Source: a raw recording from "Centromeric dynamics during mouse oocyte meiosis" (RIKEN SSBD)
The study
Confocal time-lapses of mouse oocytes in meiosis, on SUMO, PIAS ligases, Sgo2 and PP2A at centromeres, and on centromeric cohesion.

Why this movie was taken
It is one of several recordings of oocytes expressing an mEGFP fusion of PIAS1, PIAS2, PIAS3 or PIAS4, apparently to compare where these proteins are found; this one shows PIAS1. No drug or other treatment is mentioned. Left panel: fluorescence, a maximum projection of 17 planes 1.5 µm apart, so depth is lost and objects at different heights can overlap. Green is mEGFP-PIAS1; magenta is not named for this file and is probably H2B-mCherry (chromosomes). Right panel: transmitted light, middle plane only. 0.128 µm per pixel, field 33 µm, so only part of the oocyte may be in view. 218 frames, about 3 min apart, 0 to 651.4 min, with no printed clock; 110 frames are missing and black. The stage at the first frame is not recorded. Whole-field jumps are probably microscope re-centring. Images are smoothed, gamma 0.8, with one fixed contrast per channel; bleaching is uncorrected.

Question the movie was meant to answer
Where is PIAS1 in the oocyte relative to the chromosomes, and does this change over time?

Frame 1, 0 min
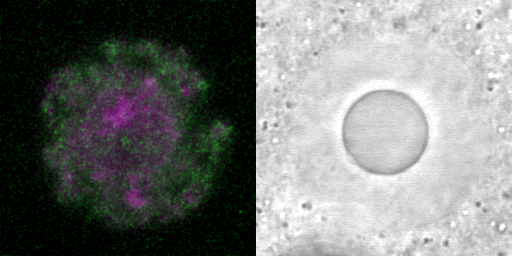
This is a fully grown mouse oocyte still in prophase I arrest, with its nucleus, the germinal vesicle (GV), intact. The transmitted-light plane shows a smooth nucleoplasm that excludes the granular cytoplasm and holds one large, spherical nucleolus, about 11 µm wide in a nucleus of roughly 23 µm. When Cdk1 becomes active, such oocytes normally dissolve the nucleolus and nuclear envelope, condense their bivalents, align them on a spindle and, after several hours, segregate homologs and extrude a polar body. PIAS1 is a SUMO E3 ligase. SUMOylation acts on chromatin and centromeric proteins, so the experiment asks whether PIAS1 sits on chromosomes or centromeres, and whether that changes as meiosis proceeds.

At present mEGFP-PIAS1 is nuclear: its weak signal fills the GV and falls to near background in the surrounding cytoplasm. It is grainy and patchy, relatively strong toward the nuclear periphery, and not concentrated on the brightest chromatin. The presumed H2B marker shows uncondensed chromatin in irregular clumps, with a faint partial rim around the nucleolus, possibly the perinucleolar arrangement of meiotically competent oocytes. Signal lying over the nucleolus may come from above or below it, since the projection merges depths.

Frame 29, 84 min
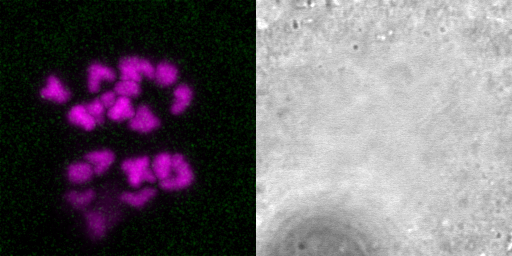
The oocyte has left prophase arrest and entered prometaphase I, presumably driven by Cdk1. The germinal vesicle outline and nucleolus were still visible at 21 min, were fading at 24 min and were gone by 30 min. Chromatin collapsed at the same time into one mass and then condensed into compact bivalents, which concentrates the presumed H2B signal. The bivalents were still clumped at 57 min; by 84 min they have separated and spread, and a ring and a cross-like form suggest homologs still joined by chiasmata. Microtubules growing around the chromosomes probably push them apart, although no spindle marker is present. The gap between two loose groups is not anaphase: the bivalents look intact and no plate has formed. They lie in a granule-poor zone left by the GV.

mEGFP-PIAS1 lost its nuclear enrichment as the envelope broke down: the excess over background fell by about half by 24 min, by more than 80% by 30 min, and was undetectable at 45 min. The drop began while the nuclear outline was still visible, as if the envelope leaked before it dissolved. Such timing fits release into the far larger cytoplasm better than bleaching, though degradation could add to it. No chromosome or centromere foci rise above the surrounding haze, so only binding too weak to detect remains possible.

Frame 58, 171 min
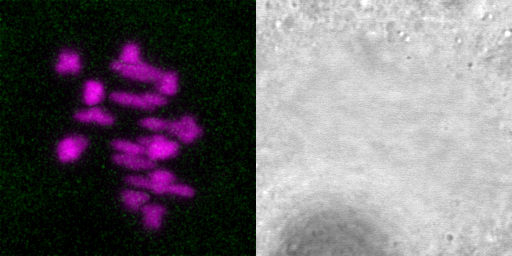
The oocyte is converting scattered bivalents into an aligned set, probably because its microtubules have become bipolar. By 141 min many bivalents had lengthened along one shared direction, and by 171 min several are parallel rods about 7 µm long, stacked in a broad, loose band across that axis. Such stretching suggests that sister kinetochore pairs of each homolog are being pulled toward opposite poles while chiasmata and cohesion hold the homologs together. This is congression, not anaphase: no two separating sets have formed. Three or four bivalents still lie to one side of the band, mostly compact, so they are probably not yet under balanced tension. Most reorganization came before 141 min; refinement since then has been modest. Faint streaks parallel to the rods in the granule-free zone could be spindle fibres, but are too weak to rely on.

mEGFP-PIAS1 remains a near-background haze, with no paired foci at the rod ends, where centromeres should lie. Stretching has therefore not brought detectable recruitment.

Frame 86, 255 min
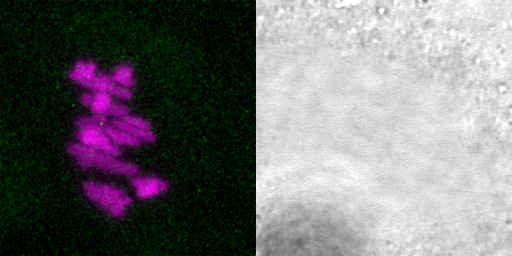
The oocyte has largely completed congression and is now in late prometaphase or early metaphase I, with its bivalents gathered into one compact but ragged band. At 198 min, chromosomes still spanned about 20 µm along the stretch axis: two compact ones lagged on one side, and a small rod lay detached on the other. By 228 min they spanned only about 12 µm, with no obvious stray, so most of the gathering fell between these times. The detached rod was probably a bivalent pulled briefly toward one pole before regaining balance, though a univalent cannot be excluded. Kinetochore reattachment and motors on chromosome arms probably drive this in-gathering.

By 255 min the rods have tilted together by roughly 15–20°, suggesting that the spindle or whole oocyte turned. Homologs remain joined, with no sign of anaphase.

mEGFP-PIAS1 remains diffuse and near background even with bivalents under tension. One tiny speck over the plate lacks a partner or persistence, so it is probably noise.

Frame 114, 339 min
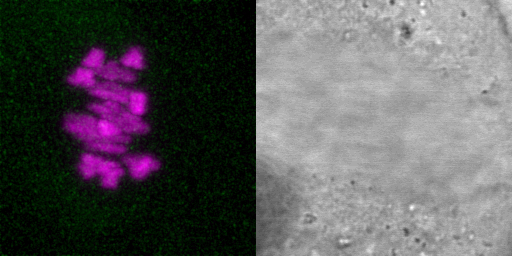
The oocyte remains in metaphase I, or late prometaphase, still correcting its alignment rather than separating homologs. The band loosened soon after 255 min, from about 12 to 14 µm across by 267–282 min: a compact chromosome then lay apart on one side and a thin rod stuck out on the other. The compact one touched the band again by 294–306 min, and by 339 min both sides have rejoined a roughly 12 µm wide band of stacked, mostly bridging rods. Bivalents evidently still shift along the spindle while their kinetochore attachments are adjusted; the unsplit plate suggests APC/C has not yet triggered separase.

The rods' tilt has partly relaxed. A dark line, possibly the oocyte edge, now appears beyond one end of the granule-poor zone, and the plate has shifted relative to a dark feature on the other side. This could be early spindle migration, but focus change or oocyte rotation could look similar.

mEGFP-PIAS1 remains a faint cytoplasmic haze, with no persistent foci at rod ends.

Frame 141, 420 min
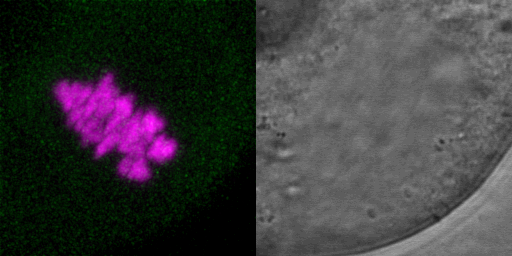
The oocyte remains in metaphase I, and its main change is a turn of the plate through about 115–130° while the homologs stay joined. The plate turned only about 20° up to 366 min, then faster, covering about 75° between 393 and 420 min. The granules, dark feature and granule-poor zone turn the same way, though the granules near the spindle seem to turn somewhat less than the chromosomes. The oocyte therefore probably rolled, perhaps with some additional spindle rotation.

Within the plate, bivalents still change position: one bulged to one side at 408 min, and compact ones remain at one end at 420 min. Kinetochore attachments are therefore probably still being adjusted, and no anaphase split is visible.

The plate is now about 14 µm from the visible cortex, which lies alongside the spindle rather than beyond a pole. Rotation therefore explains the shift seen at 339 min better than pole-first spindle migration does.

mEGFP-PIAS1 haze drops to nothing outside the oocyte, so it is at least partly cellular signal, though autofluorescence may contribute. It still forms no persistent foci at rod ends.

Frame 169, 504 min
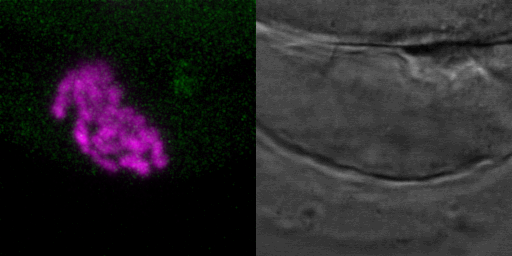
The oocyte has completed meiosis I by separating its homologs and extruding a first polar body. The plate was unsplit at 423 min and had opened into an array of separate rod-like dyads at 426 min, so anaphase began within about 3 min. APC/C had presumably activated separase, which cleaves arm cohesin, while centromeric cohesion keeps sisters paired. The two sets were about 17 µm apart at 435 min and over 20 µm by 447 min; one or two dyads trailed toward the midzone, but no laggard is evident later. By 456 min one set lay in a clear bulge, and by 504 min folded membrane separates this polar body from the granular oocyte. Its chromosomes have become broader and less distinct, perhaps through partial decondensation, although tilting could contribute.

mEGFP-PIAS1 now appears on chromosomes for the first time. Weak clusters, absent at 426 min, lie on both homolog sets by 435 min and tend toward their poleward side, where centromeres should lead. Neither H2B nor the surrounding haze brightened then, so bleed-through or stronger imaging is unlikely. The polar-body clusters fade after 462 min to a weak residue, while the oocyte's set is out of view from 462 min. A faint, partly ring-like patch, 4–5 µm wide, persists at the junction from 483 min. It may mark the midbody; autofluorescence remains possible.

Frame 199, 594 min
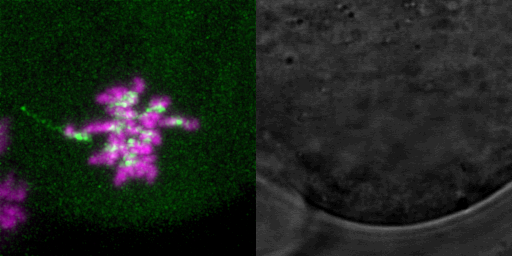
The oocyte has entered meiosis II with PIAS1 strongly bound to its chromosomes. When its set came back into view at 531 min, the dyads were condensed and scattered, and most carried a bright mEGFP-PIAS1 focus at one end, often at the apex of a V. Mouse chromosomes are telocentric (PMC8486315), so sister centromeres should lie there, although no kinetochore marker confirms this. By 561–579 min the dyads had gathered into a tight band about 14 µm long, with foci mostly near its midline and arms pointing outward, as expected once a second spindle pulls sisters toward opposite poles. By 594 min a few rods stick out on either side, one with its focus mid-length, so congression is unfinished.

Polar-body chromatin lacks such foci, and its cytoplasm carries about half the oocyte's haze. H2B is no brighter than before, so brighter imaging alone cannot explain the oocyte's foci. Their strengthening happened while this set was hidden, between 456 and 531 min.

A beaded PIAS1 thread without detectable H2B, first visible at 567 min, ran from one chromosome toward a tail of polar-body chromatin; in projection, an oocyte dyad had lain against this chromatin at 552 min. At 594 min it is 6–7 µm long and has swung by about 40°. Ultrafine DNA bridges in mitotic cells lack histones (PMC8565832), so it could be such a bridge left from anaphase I, or a spindle fibre.

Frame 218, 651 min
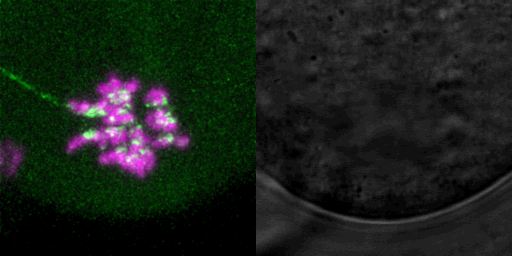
The oocyte is still in a prometaphase II-like state and has not regained the compact band it had at 567–579 min. One dyad, the one that carries the PIAS1 thread, was drawn outward until its tip lay about 10 µm from the centre of the set at 609 min, with only dim H2B between it and the rest; by 621 min it had rejoined, and by 651 min its tip was back to about 8 µm. A small group of chromosomes then lies apart on the side away from the polar body. This is unlikely to be anaphase II: the groups are unequal, and several rods keep an undivided PIAS1 focus between two arms. Kinetochore attachments are probably still being sorted.

mEGFP-PIAS1 stays in these clusters throughout, so recruitment is sustained, probably at or near sister centromeres. The visible polar-body chromatin still lacks foci.

The PIAS1 thread persists; its visible part was 5–6 µm long at 606–609 min and now leaves the field after about 10 µm. It meets the outer tip of the displaced dyad, whose bright focus sits about 3 µm inward, so a pull along it could have helped draw that dyad out. This favours an arm-linked ultrafine DNA strand over a kinetochore fibre. It no longer points at the visible polar-body chromatin, and its far end is unseen, so a bridge remains unproven.

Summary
A mouse oocyte goes from prophase I arrest through meiosis I into meiosis II. At 0 min its germinal vesicle is intact and weakly enriched in mEGFP-PIAS1. The nucleus broke down between 21 and 30 min and the PIAS1 enrichment disappeared with it, most simply by release and dilution in the cytoplasm. Condensed bivalents stretched by 141–171 min, presumably because a bipolar spindle pulled homologous kinetochores apart while chiasmata and cohesion resisted. The oocyte kept correcting alignment until about 420 min, with chromosomes leaving and rejoining the plate. Homologs separated between 423 and 426 min, presumably through separase cleaving arm cohesin; weak PIAS1 clusters appeared on both sets by 435 min, and a polar body formed. The oocyte's own chromosomes, back in view at 531 min, were condensed and carried strong PIAS1 foci. They gathered into a band by 567–579 min but loosened again and were unaligned at 651 min, with several rods keeping an undivided focus between two arms. This fits dyads whose sisters remain joined at centromeres. Neither spindle nor cohesin was labelled, so those mechanisms come from other work.

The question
The movie largely answers this. PIAS1 is nuclear but not concentrated on the brightest chromatin at 0 min, diffuse without detectable chromosomal foci through metaphase I (84–423 min), weakly clustered on both homolog sets in anaphase I (435–462 min), and strongly clustered on the oocyte's chromosomes in meiosis II (531–651 min). Foci at dyad ends or between paired arms suggest sister centromeres, but no centromere marker confirms this. The strengthening fell between 456 and 531 min, when the oocyte's set was out of view. The cytoplasmic haze rose slowly throughout, probably as more fusion protein was made, so earlier binding could have been too weak to detect. Other PIAS1 oocytes in the dataset also gain foci around the first division, but the onset varies from over an hour before anaphase I to about an hour after it. The chromosome marker is presumed.

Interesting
1. A PIAS1-positive thread without detectable H2B, first seen at 567 min, meets the outer tip of one rod and persists to 651 min. It first ran toward polar-body chromatin, and its dyad was later drawn out of the band and returned, so it may be ultrafine DNA under tension; a microtubule bundle remains possible and confidence is low. Staining for PICH, BLM and tubulin, or inhibiting topoisomerase II, would help decide.

2. Both homolog sets gained weak PIAS1 clusters in anaphase I, but only the oocyte's set carries strong foci later; the polar-body chromatin loses nearly all of its signal. Sustained recruitment may need condensed, kinetochore-active chromosomes or oocyte cytoplasm. The polar body also holds only about half the PIAS1 haze, so supply could limit it. Endogenous PIAS1 staining would test this.

3. A faint, partly ring-like PIAS1 patch persists at the oocyte–polar body junction from 483 to at least 510 min. It might mark the midbody. Another PIAS1 oocyte shows an arc of signal at the same junction, but autofluorescence is possible and confidence is low. Tubulin or MKLP1 staining, with an mEGFP-only control, would test this.

